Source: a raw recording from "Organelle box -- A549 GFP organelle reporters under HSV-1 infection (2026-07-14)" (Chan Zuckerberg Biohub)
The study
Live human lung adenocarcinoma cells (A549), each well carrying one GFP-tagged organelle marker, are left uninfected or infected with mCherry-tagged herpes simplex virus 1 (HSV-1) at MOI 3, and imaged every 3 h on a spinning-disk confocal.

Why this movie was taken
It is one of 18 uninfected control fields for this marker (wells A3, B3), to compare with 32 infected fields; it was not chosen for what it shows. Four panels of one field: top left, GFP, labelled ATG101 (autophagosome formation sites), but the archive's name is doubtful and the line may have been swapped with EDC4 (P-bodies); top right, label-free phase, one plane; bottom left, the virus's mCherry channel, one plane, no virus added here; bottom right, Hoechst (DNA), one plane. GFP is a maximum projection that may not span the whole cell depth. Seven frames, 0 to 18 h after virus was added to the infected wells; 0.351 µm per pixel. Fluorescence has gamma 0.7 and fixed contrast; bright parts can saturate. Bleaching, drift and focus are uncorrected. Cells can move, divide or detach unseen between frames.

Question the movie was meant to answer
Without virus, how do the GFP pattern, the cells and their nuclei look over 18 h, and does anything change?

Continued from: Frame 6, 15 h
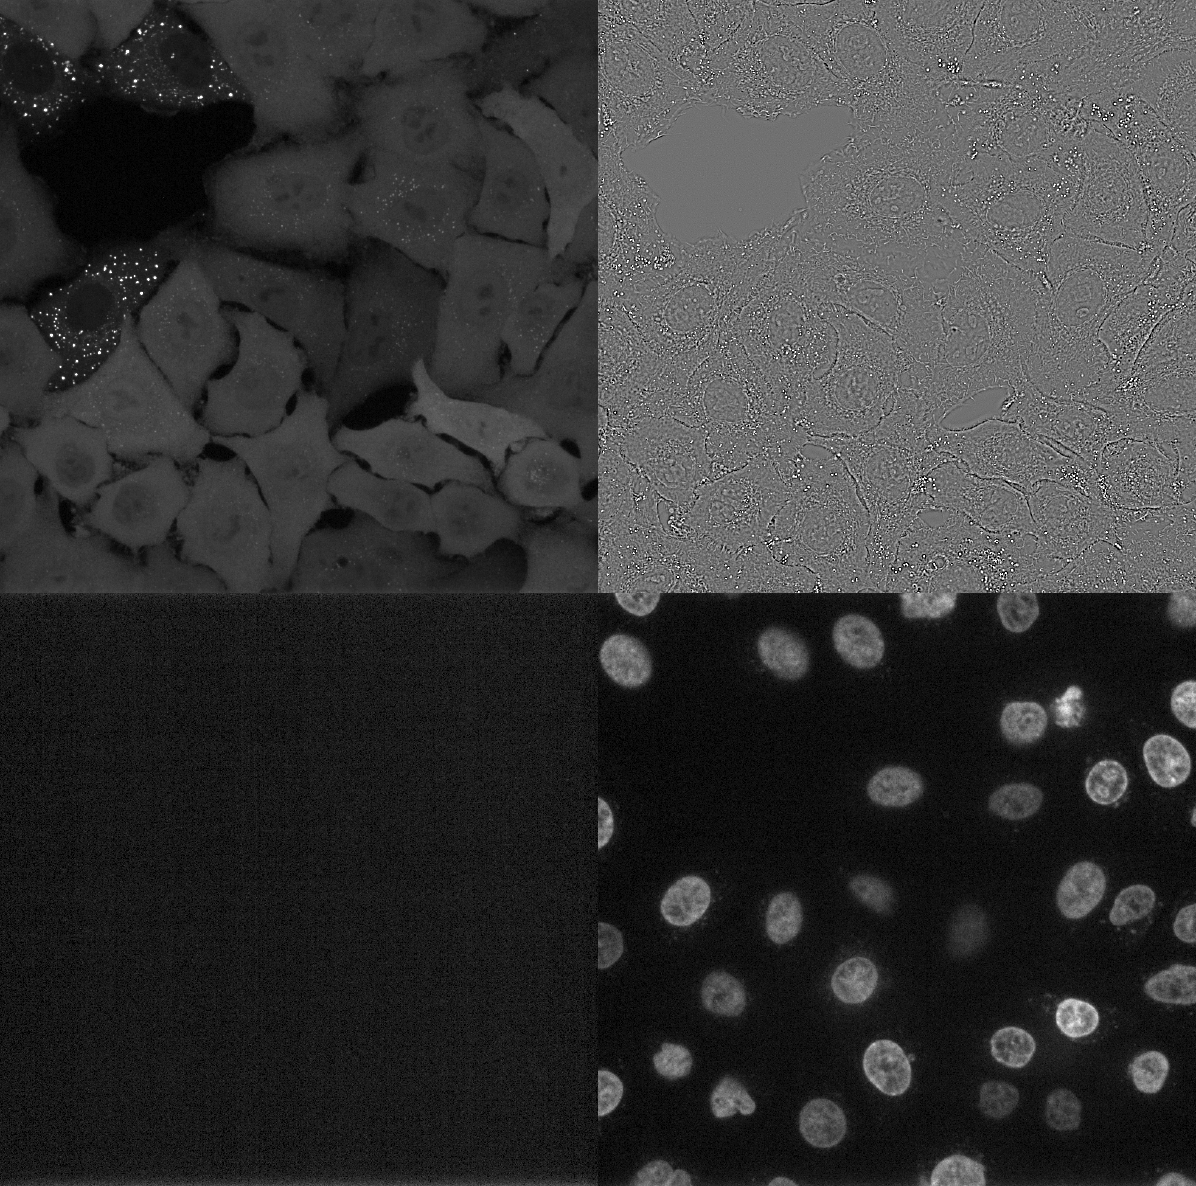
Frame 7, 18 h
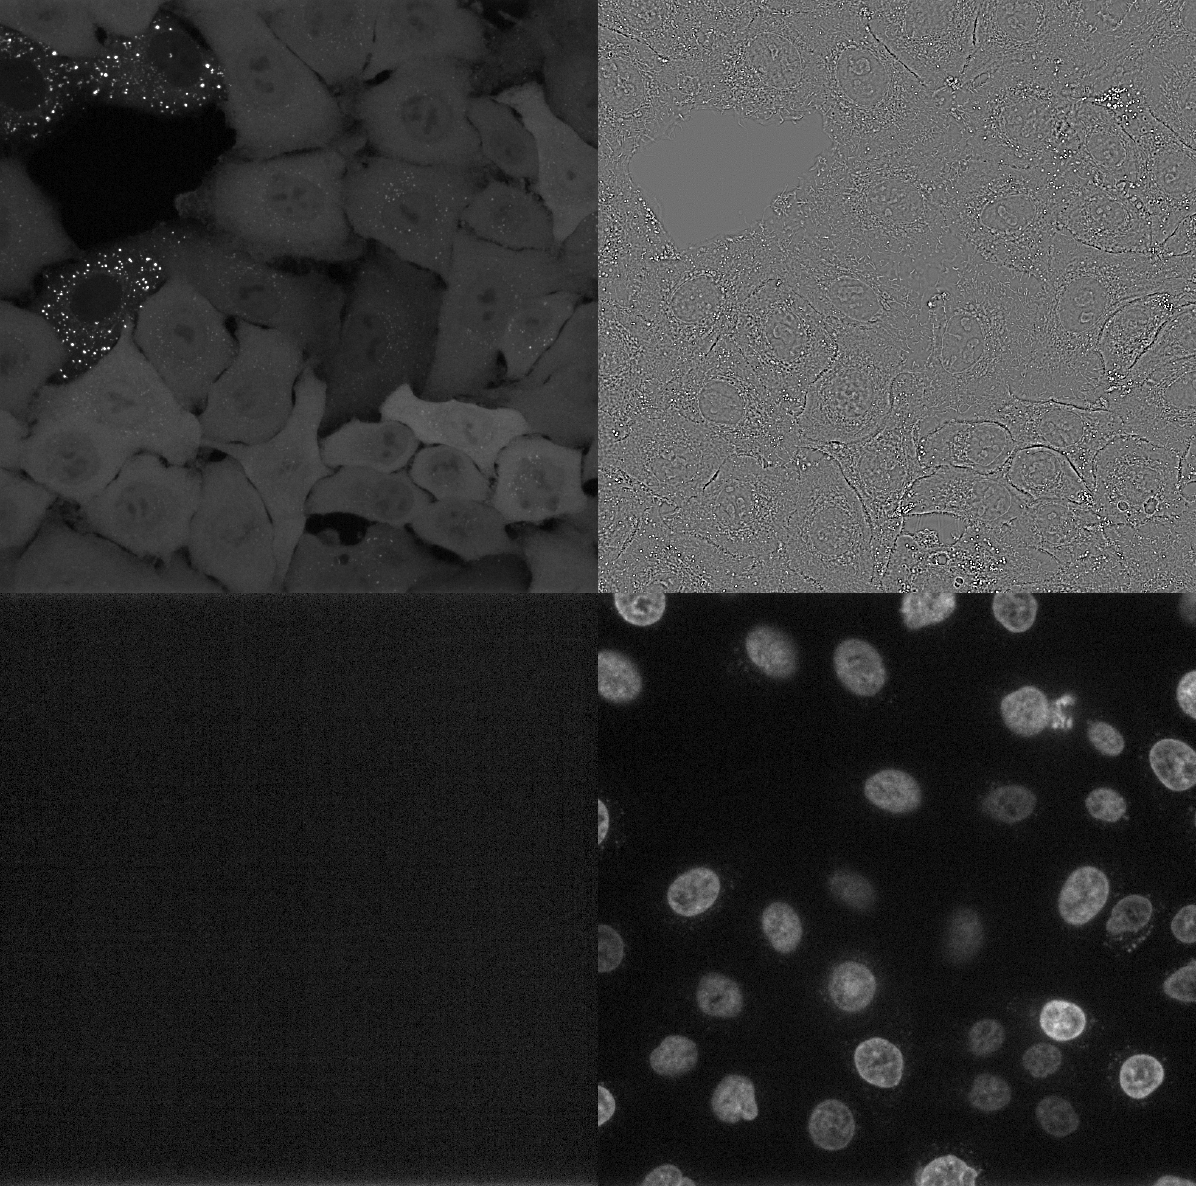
The uninfected cells are still cycling at 18 h: two more have probably divided since 15 h. In the upper right, one round nucleus is replaced by two smaller ones in adjoining cells. At lower right, a spindle-shaped cell gives way to two compact cells with smaller, dimmer nuclei, beside the pair from the previous interval. As before, mitosis fell between frames and the daughters inherit mostly diffuse GFP. The earlier lower-left daughter nuclei have each enlarged by about a quarter, one still notched, consistent with expansion in G1.

Cells close the small lower gap and advance into the upper-left space, which loses about another sixth, while a small gap already present near the bottom widens. The apoptotic remnant is smaller and broken into pieces against a neighbouring nucleus, favouring continued breakdown, though engulfment is unproven.

The GFP split remains, with abundant puncta in the same few cells and sparse specks in others, and the diffuse pool holds its higher level. With mCherry at background, this control shows that division, contact remodelling and occasional death occur without virus.

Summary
Uninfected A549 cells grow by coupling cell division to adhesion and protrusion, and they build a nearly continuous sheet. At 0 h they are spread or spindle-shaped with wide spaces between them, over a third of the field. They broaden and join contacts until, by 18 h, gaps cover about 6%; the upper-left space shrinks steadily but remains. Five cells probably divide: one between 3 and 6 h, two between 12 and 15 h and two between 15 and 18 h. Each is inferred from one nucleus giving way to two smaller ones, because mitosis fell between frames. Death is rare: two blurred DNA remnants are present from the start, and a condensed, probably apoptotic DNA body appears by 6 h and is in fragments by 18 h. A crumpled nucleus regains a smooth oval shape by 9 h. The tagged protein stays in two main patterns. A few cells keep many bright cytoplasmic puncta and dark nuclei, while most keep a diffuse pool, also present in the nucleus, with few or faint specks. The diffuse signal rises to about 1.8 times its starting level by 12 h, most steeply between 6 and 9 h, then levels off. The virus channel stays at background.

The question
The movie answers this partly. Without virus, the overall GFP split is stable, but the amount of diffuse signal is not, and fine specks in diffuse cells increase to 12 h and then fall. Other uninfected fields drift differently: from 3 to 18 h the diffuse signal rises about 1.5-fold in a second field of this well but by under a fifth in two fields of the other well. Those three fields also begin with abundant puncta that drop by 3 h, which this field does not show. Infected wells must therefore be compared with several controls, time point by time point. Cell density and contacts change substantially (compare 0 with 18 h), nuclei divide (6, 15, 18 h), and most remain smooth and textured. One field cannot give normal rates. Three-hour gaps hide punctum turnover, focus affects nuclear brightness, and the pattern cannot tell ATG101 from EDC4.

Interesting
1. Two cell types may share the well. Strongly punctate cells keep the tag low in their nuclei, most diffuse cells do not, and no cell visibly switches. Another field of this well has the same minority, and after one such cell apparently divides both daughters are punctate, so the pattern seems heritable. A very large cell at upper right, with low diffuse signal and fine scattered puncta, is intermediate. Mixed lines would confound pooled puncta counts. I am moderately sure. Single-cell cloning with sequencing of the tagged locus, plus DCP1A and WIPI2 staining, would test it.

2. The diffuse signal rises almost uniformly, in both patterns, as the cells fill the space. This could be rising tagged-protein level with density or time after medium change, or a depth or illumination effect. The rise is certain, its cause open. The crumpled-nucleus cell gains specks in the same period, but so do other cells, so a link to nuclear recovery is weak. Full-depth stacks with a constitutive reference protein, at several densities, would test it.

3. Two neighbouring spindle cells at lower right, with similar nuclei at 0 h, probably divide in successive intervals (by 15 and 18 h). They may be sisters with inherited cell-cycle timing. The timing is likely, but kinship is a guess. The first loses its fine specks through division, as P-bodies do in other cells [PMC3534667], though undivided cells lose some too. Lineage tracking from an earlier division at 10-minute intervals with a FUCCI reporter would test both.

